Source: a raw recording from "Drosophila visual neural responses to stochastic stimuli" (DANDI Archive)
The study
The authors imaged neurons of the motion-detection circuit in the optic lobe of living fruit flies by two-photon microscopy during visual stimulation. They altered ion channel expression in single cell types to ask how the timing of excitatory and inhibitory inputs sets the speed tuning of the direction-selective T4 and T5 cells.

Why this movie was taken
It is one of many recordings, from control and manipulated flies, made to measure visual responses of individual cell types. This female overexpresses the potassium channel slowpoke in Mi1, an excitatory medulla input to T4. Mi1 neurons carry GCaMP6f (brighter when calcium rises; 930 nm excitation). One fluorescence panel. The clip is an excerpt (raw frames 3793-4572 of 10105), 4 frames averaged into one, 195 frames from 0 to 59.69 s, about 0.31 s apart, assuming the stated 13 Hz (the series header says 3 Hz, taken to be an error). Averaging hides faster changes. The stimulus during the clip is not stored. Stripes or uniform flicker are probably stray stimulus light. Frames appear already motion-corrected, which can leave black margins and jumps. Fixed contrast, 1 px smoothing; scale not recorded; orientation may be rotated or mirrored. Nobody chose the clip for its content.

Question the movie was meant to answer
Does GCaMP6f fluorescence in these Mi1 neurons change over the minute, and if so, where, when and how fast?

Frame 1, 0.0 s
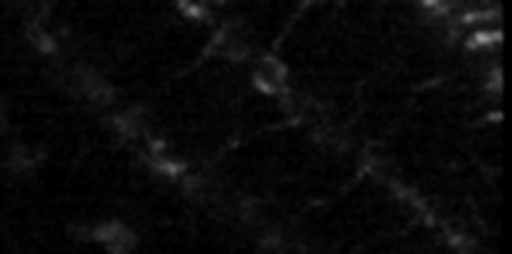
The cells are Mi1 neurons in the fly's medulla. From other work, each visual column has one: its cell body lies in the outer cortex, and a thin neurite runs down through the layers, with arbors mainly in M1, M5 and M9-10. When light brightens, L1 hyperpolarizes and releases less glutamate, and Mi1 depolarizes. That sign inversion needs the glutamate-gated chloride channel GluClα, and partly the GABA-gated channel Rdl, and is spread over several synapses rather than resting on the L1-Mi1 synapse alone (PMC6845231). Calcium then enters, and Mi1, which is cholinergic, excites T4 dendrites in M10 (PMC5435463). The timing of that excitation helps set T4's speed tuning. Here Mi1 carries extra slowpoke, a potassium channel opened by depolarization and calcium, which should hasten repolarization and probably trims or shortens the calcium response. This clip alone cannot test that, lacking a control and a stimulus record.

At the start, GCaMP6f fluorescence is low in most of the tissue. Patchy arbors line up in oblique bands, probably medulla layers, and faint thin neurites run across the spaces between them, as columnar cells would. The brightest are compact varicosities or arbor pieces at one edge of the field. A ring with a dark centre could be a cell body with GCaMP6f excluded from its nucleus, or a looped arbor. One frame cannot separate higher calcium from more indicator or better focus; only changes over time will.

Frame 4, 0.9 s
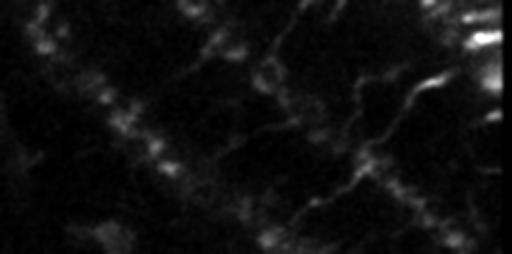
One Mi1 cell seems to have raised its calcium along its length, and others rose with it, as expected if brightening light relieved L1's glutamatergic inhibition and depolarized them. A single neurite, barely visible at first, now runs from near the edge varicosities through the middle arbor band to the deeper one. Most of its rise comes between 0.3 and 0.6 s and then levels off, while the edge arbors keep brightening to 0.9 s. Depolarization probably spreads along so short a cell within milliseconds, so that lag more likely reflects local calcium entry and clearance, or different columns.

The edge, middle and deep arbors fit M1, M5 and M9-10, tentatively. The ring lies within the middle band and meets a neurite, so a looped arbor is now likelier than a cell body. Its bright spot fades as the others rise, and the patch beyond the deep band barely changes. The response is therefore uneven, although a slight focus shift could contribute.

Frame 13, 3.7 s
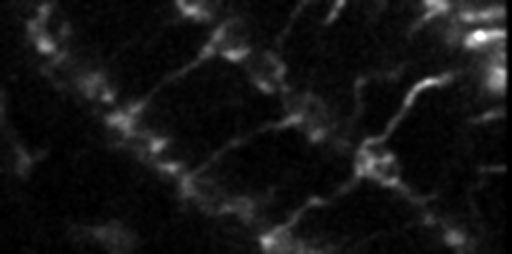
Mi1 calcium probably keeps rising across many columns, interrupted by one brief dip, while the focal plane makes smaller changes. Between 0.9 and 3.7 s the main Mi1 cell's curve and middle arbor, the deep arbors and several neighbours brighten, and two neighbours' neurites become traceable from the middle to the deep band. The outer edge arbor, already bright, gains little. So wide a gain continues the rise that began at 0.6 s, as sustained relief from the inhibition downstream of L1 would predict.

At 3.1 s several Mi1 cells dim together with little change in shape, then brighten by 3.7 s, although the edge spot does not dim. A shared fall and recovery could mean inhibition returned and then lifted, but a single cycle is weak evidence.

Focus contributes too. The main cell shows a looped middle arbor and a more continuous neurite while the kinked neurite weakens, as a plane moving between their columns would produce. That exchange does not last: by 3.7 s the kinked neurite has returned to about its 0.9 s brightness. The first ring is still visible, and the patch beyond the deep band has dimmed only slightly.

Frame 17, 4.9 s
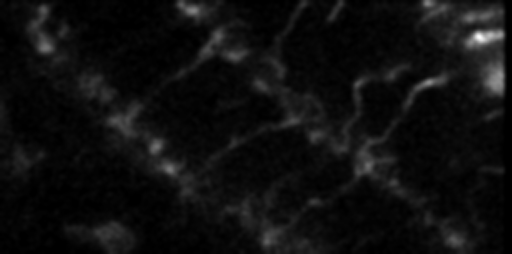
Mi1 calcium probably stays high to 4.3 s and then begins to fall, while the plane drifts toward a neighbouring column. Two neighbours' neurites and the deep arbors are at or near their brightest at 4.3 s. By 4.9 s they, the main cell's neurite and its deep arbor have all dimmed, as they would if inhibition downstream of L1 returned, but leaving focus would dim them too.

The kinked neurite goes the other way. It brightens sharply at 4.3 s and by 4.9 s can be followed into the middle band beside the main cell's arbor, so it probably belongs to a neighbouring column. Meanwhile the main cell's looped arbor thins and loses its far side, and the patch beyond the deep band brightens slightly. That exchange favours a plane shift; the living brain probably moves slowly with muscle or gut activity. The bright patch at the edge falls at 4.0 s and recovers by 4.9 s, out of step with these cells, so no single shared calcium change explains the interval. The small common dimming at 4.0 s is too brief to count as a response.

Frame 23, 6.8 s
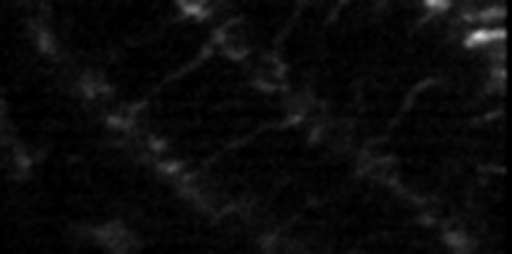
Neighbouring Mi1 columns now part ways. The main cell's neurite and middle arbor, and the kinked neurite beside it, fade over about 1.5 s, with the largest loss between 5.2 and 5.8 s. Two other columns keep their neurites and are only a little dimmer at 6.5 s than at 5.5 s. The outer edge arbor stays bright, and a small process below it brightens to 6.5 s. A tilt or drift of the focal plane off the main cell probably explains the lasting loss, although a calcium fall confined to some columns would look similar.

Faster and more shared, most neurites and arbors dim at 5.8 s, recover by 6.2-6.5 s and dim again at 6.8 s. Similar brief dips came at 3.1, 4.0 and 4.9 s, but five dips about three samples apart are too few to establish a rhythm. Inhibition returning briefly under a changing stimulus could drive calcium this way. Brain movement remains an alternative, because the middle arbors also change shape at 6.8 s.

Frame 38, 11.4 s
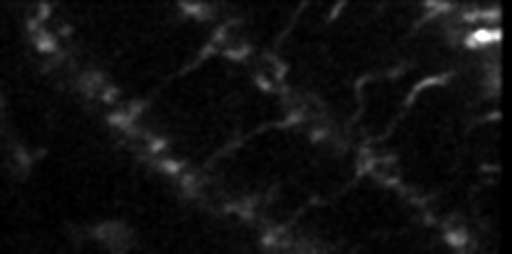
Calcium probably rises across many Mi1 columns between 10.2 and 11.4 s, about ten seconds after the rise at 0.6 s. The outer edge arbors lead, brightening clearly by 10.5 s. The main neurite, middle and deep arbors follow from 10.8 s, and by 11.4 s the outer arbor matches its earlier peak. Relief from the inhibition downstream of L1 would depolarize these cells together. The patch beyond the deep band brightens too, by about half, while the main cell's middle arbor roughly triples. So unequal a gain argues against a uniform increase in light, but some of it may be focus.

Before this, the columns peaked at different times: the main cell's neurite at 7.1 s, then another column's looped middle arbor and some deep varicosities at 8.3 s. All were dim by 9.8 s. That handover could be column-specific calcium or the plane crossing columns. Focus clearly contributes later: at 10.5 s only a fragment of the main neurite shows as the kinked one reappears, and by 11.4 s both are visible.

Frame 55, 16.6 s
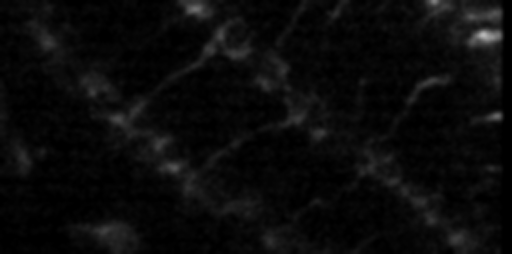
Mi1 calcium probably stays high across many columns until about 13.2 s, then falls in two steps with a brief, strong resurgence between them. The main cell's neurite, looped middle arbor and deep arbor are bright by 12.3-13.2 s and dim by 14.8 s. At 15.4 s they flare together with the neighbours' middle arbors and the deep band, several reaching their brightest of the interval, then fade from 15.7 s and are dim by 16.6 s. The neurite keeps its curve throughout, which favours calcium over focus. Returning inhibition would hyperpolarize Mi1 and cut calcium entry; clearance would then lower GCaMP6f fluorescence. A flare of one or two samples could also be the tissue passing through best focus, because even the patch beyond the deep band joins it.

The columns do not all follow. The outer edge arbors and far deep arbors hold up longer than the main cell, with their largest loss after 15.7 s. Two other neurites remain traceable at 16.6 s, a short edge process brightens, and the patch beyond the deep band is slightly brighter, so a simple loss of light is unlikely. Focus still shifts: the kinked neurite mostly drops out by 12.3 s, and another column's middle arbor opens into a clearer ring at 16.6 s.

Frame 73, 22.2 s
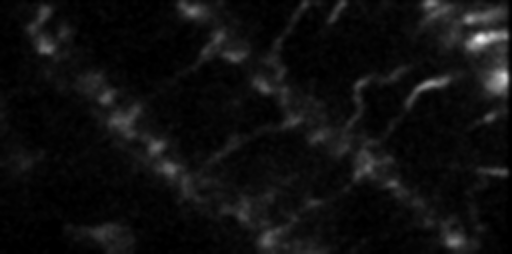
Mi1 calcium probably stays low across many columns for about three seconds, then rises abruptly together. The main cell's neurite and middle arbor, the two other traceable neurites and the deep arbors are all dimmer by 17.5 s and faintest by 19.4-20.0 s. The outer edge arbors fall to their low level as well. The main neurite starts to recover by 20.3 s, and the largest gain, shared by outer, middle and deep arbors, comes by 20.6 s. After a dip at 20.9 s the higher level largely persists to 22.2 s. Renewed relief from the inhibition downstream of L1, depolarizing Mi1 and admitting calcium, would fit. The patch beyond the deep band joins in only weakly, again arguing against a uniform gain in light.

Focus also shifts: the kinked neurite reappears at 20.6 s and is brighter than the main one at 20.9 s, while the neighbouring column's ring stays open-sided and its neurite thinner than at 16.6 s. The new bright edge spot probably moved partly into view as the tissue shifted. This rise follows the 10.6 s one by ten seconds, as that followed the first, so a slow stimulus cycle is plausible.

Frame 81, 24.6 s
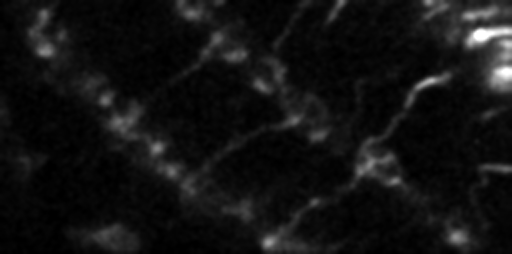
Mi1 calcium probably dips and then rises further, extending the increase that began at 20.6 s. Between 22.5 and 23.1 s the outer edge arbors, the main cell's neurite, its middle arbor and its deep terminal all brighten within about 0.6 s, and the kinked neurite brightens too. Joint brightening of two columns that usually swap visibility favours shared depolarization, as release from inhibition downstream of L1 would produce, over focus alone. After a brief shared dip at 24.0 s the outer arbors are bright again by 24.6 s, while the main neurite and deep terminal fluctuate. This suggests sustained calcium in the outer arbors, although some reach the display limit.

From 23.4 s focus takes over as the clearer cause of change. The kinked neurite fades almost completely while the main cell's middle arbor opens into a loop and its path to the deep terminal stays continuous. The patch beyond the deep band also brightens during the rise, by roughly half, so a shared gain in focus may contribute. The edge spot brightens with the outer arbors, so calcium probably contributes there as well as movement into view.

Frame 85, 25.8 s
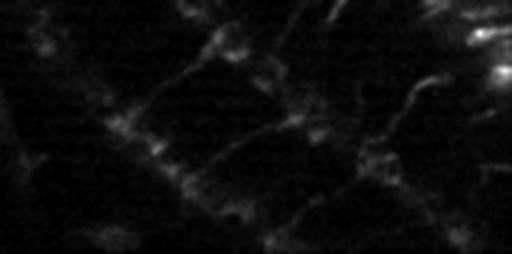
Mi1 calcium probably falls from its recent high, ending the sustained signal in the outer arbors. The outer edge arbors and the main cell's neurite, middle arbor and deep terminal all dim by 24.9 s, then decline more slowly and unevenly. The neurite keeps its curve, so calcium loss is plausible: returning L1 inhibition would hyperpolarize Mi1 and reduce calcium entry while pumps clear what remains. Extra slowpoke current could help repolarize the cells, but nothing here isolates its effect.

Focus probably adds to the loss by 25.8 s. Two other columns' neurites become easier to follow from the middle to the deep band as the main terminal fades further. The patch beyond the deep band, which declines only slowly until 25.5 s, drops abruptly while a small process near it sharpens, which suggests a plane shift. The bright edge spot falls by 24.9 s but partly recovers from 25.5 s, out of step with the neurite, so one shared calcium decline does not explain everything.

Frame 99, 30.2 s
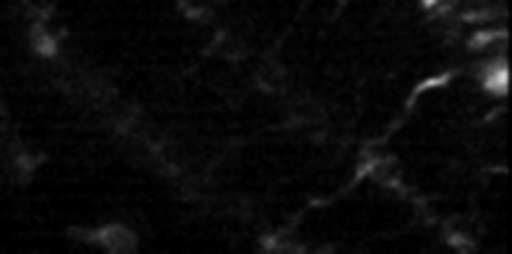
The focal plane probably moves away from the main Mi1 cell and then back through its column, so most of this change concerns which columns are sampled. The main neurite, middle arbor and deep terminal nearly vanish by 27.4 s, while another column's neurite and middle arbor stay clear. By 30.2 s the main cell can be followed from its curved neurite to its deep terminal, while the other columns' neurites and most of the deep band have almost gone. The patch beyond the deep band sharpens into a rounded structure with a short process. A newly exposed margin from 29.5 s supports tissue displacement.

Calcium may add to this. Several columns and the outer arbors are dim together at 28.0 s, as returning L1 inhibition would predict, but recovery is uneven. The main cell's later brightening could include depolarization, since a patterned stimulus can excite columns separately. However, one outer arbor dims from 28.6 s while the edge spot broadens and brightens, so no shared calcium rise is evident.

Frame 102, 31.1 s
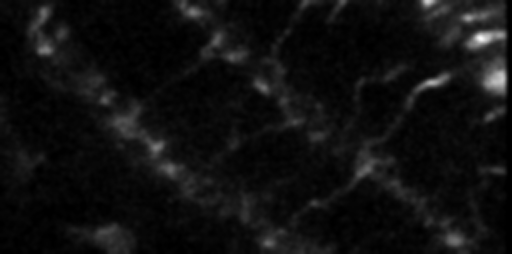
Many Mi1 columns probably depolarize and raise calcium between 30.5 and 31.1 s, as the focal plane also returns to them. The deep arbors begin to return by 30.5 s. By 30.8-31.1 s the deep and middle arbors, several neurites and the outer edge arbors have all brightened, the kinked neurite among them. The outer arbors keep their outline while brightening, as they would if weaker inhibition downstream of L1 let Mi1 depolarize. The onset comes about ten seconds after the one at 20.6 s.

The main cell barely shares the gain: its neurite and deep terminal end little brighter than they were at 30.5 s. It was already bright, so it may have risen earlier, or the plane may simply have sat on its column first. Several returning neurites regain fine shape as well as brightness, so part of their recovery is focus. The rounded structure beyond the deep band also brightens, while a smaller patch near it nearly disappears at 30.5 s and then partly returns. That brief mismatch again points to a shifting plane.

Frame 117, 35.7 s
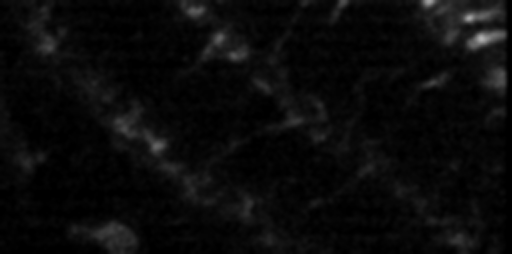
Mi1 calcium probably stays raised until 33.8 s and then falls across several columns by 35.1 s, while the focal plane also leaves the main cell. After a dip at 32.0-32.3 s, the outer arbors and the far deep and middle arbors climb to a peak near 33.8 s. The main cell's neurite then dims along its length between 33.8 and 34.5 s. Its brighter outer piece stays visible as a fragment while the curve drops out, so the apparent piecemeal loss may only be a weak signal falling below detection. The dimming of middle and deep arbors between 34.2 and 35.1 s is more widely shared, as returning inhibition would predict.

The outer arbors dim at 34.5 s, brighten again at 35.1 s and dim by 35.7 s. They outlast the main cell, but the far deep arbors and one neighbour last about as long, so this looks like a difference between columns or planes rather than a property of one compartment. One neighbouring neurite and its ring remain visible, and the rounded structure stays sharp, so focus still contributes.

Broad dimming near 5, 16, 25 and 35 s makes a ten-second cycle more plausible, although slow brain movement could share that period.

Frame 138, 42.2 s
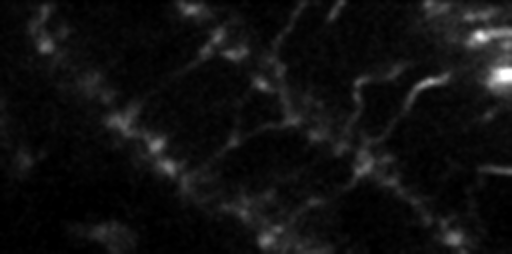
Mi1 calcium probably rises across many columns from 40.3 s, in two steps, while the focal plane returns to the main cell. Most neurites and arbors are faint at 36.9 s and again from 39.1 to 40.0 s. The kinked neurite appears abruptly at 40.3 s; the main neurite and the middle and deep arbors follow by 40.6 s. A second gain between 41.2 and 42.2 s adds most to the outer and deep arbors. Weaker inhibition downstream of L1 would predict so wide a rise. The kinked column's early lead suggests that the plane lay nearer to it at first. The black margin retreats as the edge spot saturates, so movement into view may explain part of that spot's jump.

Between the dim phases, a different set of parts brightens at 37.5-37.8 s: the middle arbors farthest along the band, one outer process, the rounded structure and the patch beyond the deep band. The main neurite barely joins, so column-specific calcium or a plane excursion could explain it. Onsets near 0.6, 10.6, 20.6, 31 and 40.5 s fit a regular ten-second cycle, although plane movement shares that timing.

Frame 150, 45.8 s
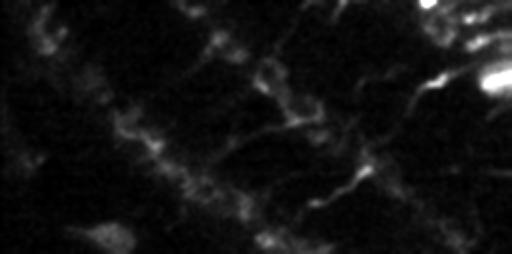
Mi1 calcium probably peaks at 42.5 s and then falls unevenly until 45.2 s, when a plane shift brings new parts into view. At 42.5 s the main neurite, its middle arbor and deep terminal, the deep band and a neighbour's middle arbor are all near their brightest since the rise began. After a sharp dip at 42.8 s they partly recover, then dim through 44.0-45.2 s, as returning inhibition would predict. The outer and far deep arbors hold up better than the main cell. The rounded structure beyond the deep band brightens on balance meanwhile, so focus was already drifting.

From 45.5 s other columns' middle arbors open into clear loops and a looped outer arbor appears. By 45.8 s two separate stretches of the main neurite brighten sharply, one near the edge and one between the middle and deep bands, while the curve between them recovers less. The kinked neurite fades. This suggests a tilted plane, though calcium may add to the brightest stretches. The main neurite now extends faintly toward the edge spot, which may be this cell's own outer arbor. The rounded structure tapers into a process like a cell body. If the edge arbors are M1, an Mi1 body should lie on the other side, so it may be another cell type; if it is an Mi1 body, the layer order is reversed.

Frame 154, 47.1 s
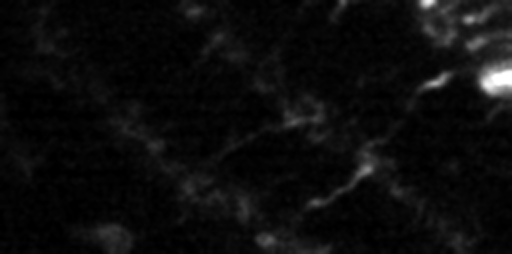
Mi1 calcium probably falls across many columns, but the columns do not fall together. The far middle-band loops lose much of their brightness between 45.8 and 46.5 s, and the deep arbors decline more gradually to 47.1 s. The main cell instead peaks at 46.2 s, dips at 46.5 s and is bright again at 46.8 s, as its curve stays continuous between the two bright stretches of neurite. The nearest column's looped middle arbor also stays bright to 46.8 s. Calcium may therefore stay higher in these columns, or the plane may lie along them while leaving the others.

At 47.1 s the main neurite dims as well, along with the outer arbors, the neighbouring column's neurite and middle arbor, and the rounded structure. The main and neighbouring neurites and the outer arbors keep their outlines, as they would if returning inhibition lowered Mi1 calcium. The rounded structure may not be an Mi1 cell, so its joining in leaves a shared loss of focus or light possible.

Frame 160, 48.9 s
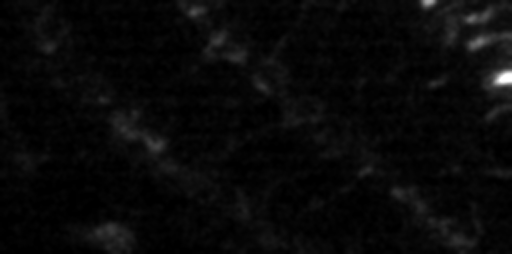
Calcium probably keeps falling in the main Mi1 cell and the neighbour with the looped middle arbor, as the focal plane also leaves their columns. The main neurite loses most of its brightness between 47.1 and 47.7 s and is reduced to fragments by 48.9 s. Its outer piece briefly recovers at 48.3 s, but the lower stretch keeps fading. The neighbour's neurite and loop fade over the same period. Returning L1 inhibition would lower calcium in both cells.

Other columns do not follow. Middle and deep arbors farther along the bands become clearer by 48.9 s, and one outer arbor brightens slightly from 48.0 s while a looped one beside it loses its shape. That exchange favours a plane shift, although column-specific calcium is possible. The edge spot shrinks alongside the main neurite, weakly supporting it as that cell's outer arbor; its saturated core could hide a calcium change. The rounded structure persists, so a general loss of light is unlikely.

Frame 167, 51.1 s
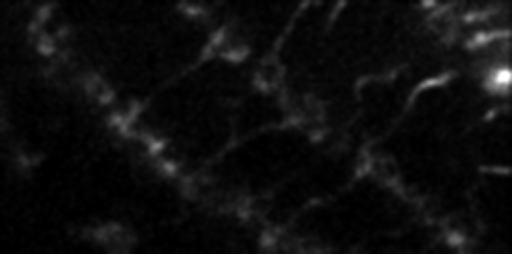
Mi1 calcium probably rises across many columns between 50.2 and 51.1 s, after a further low phase that leaves most neurites and the deep arbors faint from 49.2 to 50.2 s. By 50.5 s the deep arbors, several middle arbors and parts of at least three columns' neurites brighten together, and most gain more by 51.1 s. The main and kinked neurites return together, which favours shared depolarization, as release from inhibition downstream of L1 would produce.

Focus also changes. The main neurite reappears first at its outer piece and in its stretch between the middle and deep bands, both visible at 50.5 s, and the curve joining them fills in by 51.1 s. Depolarization would cross the cell far faster, so a tilting plane or weak signal becoming detectable is likelier. Another column's middle-to-deep neurite becomes clear only at 51.1 s. The outer arbors change less, while the rounded structure ends slightly dimmer.

This onset follows the one at 40.5 s by ten seconds. So regular a series suggests a timed stimulus, though plane movement still shares its timing.

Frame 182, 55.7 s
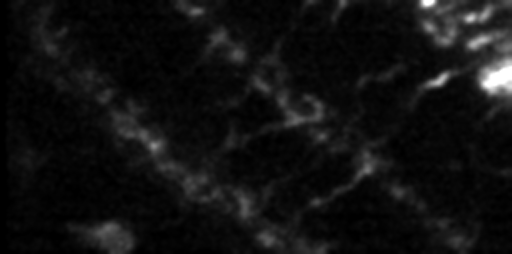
Mi1 calcium probably peaks at 52.3-52.9 s, falls sharply by 53.5 s and recovers by 53.8 s, before the focal plane shifts. The main cell, its neighbours, the deep arbors and the outer arbors dim and recover together while largely keeping their shapes, as a brief return of inhibition would predict. The rounded structure dims too, so a shared loss of light or focus remains possible. A shorter common dip at 52.0 s interrupts the climb.

At 54.8 s the outer arbors and edge spot brighten strongly, and so do the main neurite's outer stretch and its stretch between the middle and deep bands. After a partial dip the looped outer arbor, edge spot and rounded structure are bright by 55.7 s. The curve between the main neurite's bright stretches stays weak, the kinked neurite fades, and another column's middle arbor opens into a loop. That mixture favours a tilted plane, with calcium perhaps adding to the outer rise. A thin link now joins the main neurite to the edge spot, strengthening the case for its own outer arbor.

This resembles the view at 45.8 s, about ten seconds earlier, so tissue movement may itself repeat on the same cycle.

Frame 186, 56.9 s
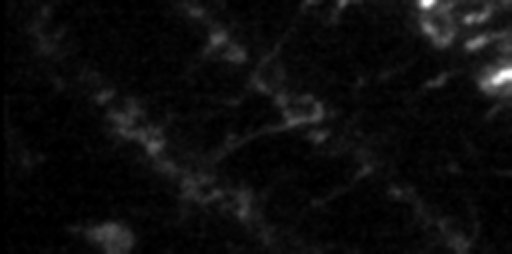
The main Mi1 cell probably loses calcium as the focal plane moves off its column. Its outer neurite piece and its stretch between the middle and deep bands fade progressively from 55.7 to 56.6 s, and its deep terminal has largely gone by 56.3 s. The edge spot shrinks to a bright core over the same period, which again fits its being this cell's outer arbor. Returning L1 inhibition could lower calcium throughout the cell.

The neighbour with the looped middle arbor does not follow at first: its loop stays clear, its neurite becomes more continuous toward the deep band, and the deep arbors farther along hold or brighten to 56.3 s. That contrast favours a plane shift or column-specific calcium. From 56.6 s those deep arbors and the loop dim too, while the outer arbors decline only modestly, so a wider calcium fall may be starting. Even then, another column's outer-to-middle neurite becomes clearer at 56.9 s, so focus still contributes. The sequence resembles 45.8-48.9 s, but tissue movement could repeat it.

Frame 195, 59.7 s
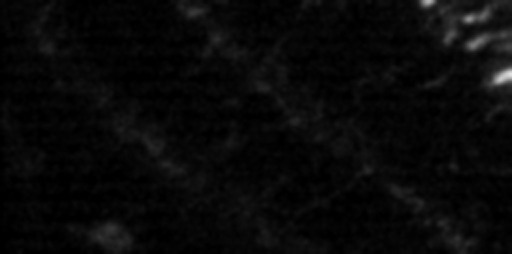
Mi1 calcium probably falls across many columns, confirming the wider decline suspected at 56.6 s, while brief plane excursions expose individual cells. The deep arbors and the neighbour's neurite and loop dim by 57.2 s, partly recover in places at 57.8 s and are faint by 58.5-58.8 s. Returning inhibition would predict this. Most outer arbors fall to near their lowest level too; only the edge spot and the looped outer arbor, which loses its shape, hold up longer. The rounded structure dims as well, so lost focus or light may contribute.

At 57.8 s the kinked neurite and a nearby outer piece, probably the main cell's, brighten sharply as the edge spot expands. At 59.1 s another column's neurite appears from the outer side to near the deep band, then almost vanishes by 59.7 s. Such one-column flashes could be local calcium, but plane movement is likelier.

This low phase roughly matches those near 9, 19, 28, 39 and 49 s. Mi1 fluorescence therefore varies over seconds, with rises about every ten seconds. That regularity points to a timed visual drive, but without the stimulus record or a motion reference it cannot be proved, and slowpoke's effect cannot be isolated.

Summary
Mi1 cells carry light-increment signals through the medulla to T4. From other work, brightening reduces L1's glutamate release; relief from glutamatergic inhibition, partly with GABAergic inhibition elsewhere in the circuit, lets Mi1 depolarize (PMC6845231), so calcium enters and acetylcholine excites T4. Extra slowpoke current probably hastens repolarization.

In this movie, Mi1 calcium probably rose and fell across many columns. Arbors and neurites were dim at first and then brightened together at about 0.6, 10.6, 20.6, 31, 40.5 and 50.7 s. Each rise was followed by several bright seconds, then a fall, with low phases near 9, 19, 28, 39, 49 and 59 s. The main cell had already brightened at 28.9 s, before its neighbours.

The focal plane also moved through the columns. At 30.2 s the main cell was traceable while most neighbours had vanished; at 45.8 s its neurite showed as separate bright stretches. Such exchanges cannot be calcium alone. They partly repeat with the same period, so the plane and calcium are entangled.

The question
The movie answers this largely for where, when and how fast, but not for why. GCaMP6f fluorescence clearly changes, in neurites and in the outer, middle and deep arbors. Shared rises took about 0.3-0.9 s and recurred about every 10 s, if the stated imaging rate is right; averaging hides anything faster. The best calcium evidence is shared change with little change of shape: the rises at 0.3-0.9 s, 10.2-11.4 s, 20.0-20.6 s and 22.5-23.1 s, the fall after 15.7 s, and the dip and recovery at 52.9-53.8 s. Single-column changes, as at 30.2 and 45.8 s, are confounded by plane shifts. Five other recordings from the dataset, including one from a control fly, also vary with a period of about ten seconds. In three of them, the control included, the rises fall at nearly the same point of the recording schedule as here. A timed stimulus is therefore the likeliest driver. The cycle does not depend on extra slowpoke; without the stimulus record, a motion reference and more control flies, the movie cannot show what slowpoke does to the response.

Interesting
1. The ten-second cycle. Rises repeat at nearly fixed intervals and match the timing of recordings from other flies, which spontaneous gut or muscle activity should not do. Movement triggered by the stimulus could still share the rhythm. Confidence is high for the rhythm and moderate for a visual cause. Align to the stimulus log, record in darkness and co-express a calcium-insensitive red marker.

2. Columns and compartments differ within a cycle. The kinked neurite tends to brighten early, the main cell next, and the neighbour's loop and looped outer arbor late. The outer arbors outlast the main cell in some falls, but not the far deep arbors, so there is no good sign that one Mi1 compartment holds calcium longer. A moving stimulus could excite columns in turn, or the plane could sweep through them. Confidence is low to moderate. Image whole single cells volumetrically, with and without extra slowpoke, at lower gain.

3. A rounded structure with a tapering process lies beyond the deep band. It follows the main cell only weakly and brightens most when the looped outer arbor appears, as if both lay in one displaced plane. It may be another cell type labelled by the driver. If it is instead an Mi1 body, I have reversed the layers, and the edge arbors could be the T4-contacting output. Confidence is low. A z-stack with a neuropil counterstain and single-cell labelling would decide.

